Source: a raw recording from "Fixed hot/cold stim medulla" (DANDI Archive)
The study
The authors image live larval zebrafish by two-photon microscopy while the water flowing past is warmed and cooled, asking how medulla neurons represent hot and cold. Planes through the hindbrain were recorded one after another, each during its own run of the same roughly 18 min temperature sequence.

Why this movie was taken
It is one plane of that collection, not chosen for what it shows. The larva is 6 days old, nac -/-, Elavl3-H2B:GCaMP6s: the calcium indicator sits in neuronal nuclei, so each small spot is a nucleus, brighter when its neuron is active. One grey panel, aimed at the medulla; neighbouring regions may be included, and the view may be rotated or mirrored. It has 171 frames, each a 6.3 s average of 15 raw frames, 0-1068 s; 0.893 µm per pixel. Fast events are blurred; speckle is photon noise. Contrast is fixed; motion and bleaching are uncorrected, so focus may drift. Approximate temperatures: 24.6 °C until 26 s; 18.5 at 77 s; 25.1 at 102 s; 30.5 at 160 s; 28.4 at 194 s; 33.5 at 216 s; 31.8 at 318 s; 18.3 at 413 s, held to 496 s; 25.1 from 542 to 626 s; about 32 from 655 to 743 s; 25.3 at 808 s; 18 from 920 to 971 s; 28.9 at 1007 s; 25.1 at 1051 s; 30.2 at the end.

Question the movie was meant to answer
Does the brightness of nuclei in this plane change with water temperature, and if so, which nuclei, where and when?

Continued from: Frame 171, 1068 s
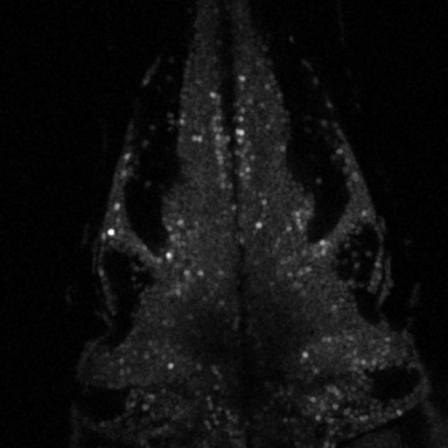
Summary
Water temperature sets this ectotherm's body temperature, and thermal input probably reaches hindbrain neurons through trigeminal afferents, which are not seen here. Three response types stand out. First, a bilateral network recruited by falling temperature: clusters between the lateral neuropils, groups just rostral to them, and rostrolateral neurons. It activated at 38–75, 339–415, 766–804 and 873–924 s, sometimes starting near 29 °C. It paused when cooling slowed (823–861 s), faded during both 18 °C holds (421–459 and 930–974 s) and was largely silenced by rewarming. Falling temperature and thermal history therefore probably matter more than absolute cold, although the weak response to the last mild cooling suggests that depth, adaptation or plane also counts. Second, hindbrain neurons between the neuropils joined late in all three deep coolings (75–82, 402–415, 917–930 s), reaching the caudal end in the last two. Third, periventricular medullary neurons stayed bright through both cold holds and faded on rewarming; a few were also bright before cooling. Warming recruited few neurons. Brief broad events at 119 and 609 s came at about 25 °C with smeared nuclei, so they probably reflect movement or arousal.

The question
Yes for groups, only partly for single nuclei. The lateral and rostrolateral network is most secure: its onset at 339 s and growth at 880–898 s occurred with nearly steady anatomy. The periventricular signal survives a plane-matched comparison: less than half the bright area at 823–867 s (24–25 °C) as at 503–515 s (19–21 °C). A rostral midline pair lit up in all three rewarmings from cold (101–132, 515–565, 986–1030 s) but not when 24–25 °C water was heated. Other warming responses are less certain: a group at one medullary edge, a column seen in both warm holds, and waves at 220 and 666 s. The plane follows recent temperature: even frames at 25 °C before and after cold (25, 546 s) match poorly, so tissue movement can mimic tuning. One plane, saturated bright cells and no behavioural record prevent firm cell-by-cell assignment.

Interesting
1. Thermal hysteresis: the lateral network is active at about 29 °C during cooling (339 s) but mostly silent near 21 °C during rewarming (88, 515 s). This could encode rate of change or contrast with recent temperature. I am moderately confident; matched ramps at several speeds and baselines, with volumetric registration, would test it.

2. Late medullary waves: they build over about 20 s with sharp nuclei, and similar late rises occur near 400 and 910 s in a deeper plane of this larva and in another larva, so cold probably drives them. Whether they are sensory, premotor or a direct cold effect is open; larvae cooled to 11 °C show hindbrain calcium surges (PMC8996001). Tail or fictive-motor recording would help.

3. Slow cold cells: the periventricular population keeps its signal while the lateral network adapts, in two holds. It could report cold level, or cold-slowed calcium clearance in already active cells. Confidence is moderate. A neuron across the midline, bright from 427 to 503 s, did not clearly repeat this in the second hold. Longer holds tracked in three dimensions would test both.

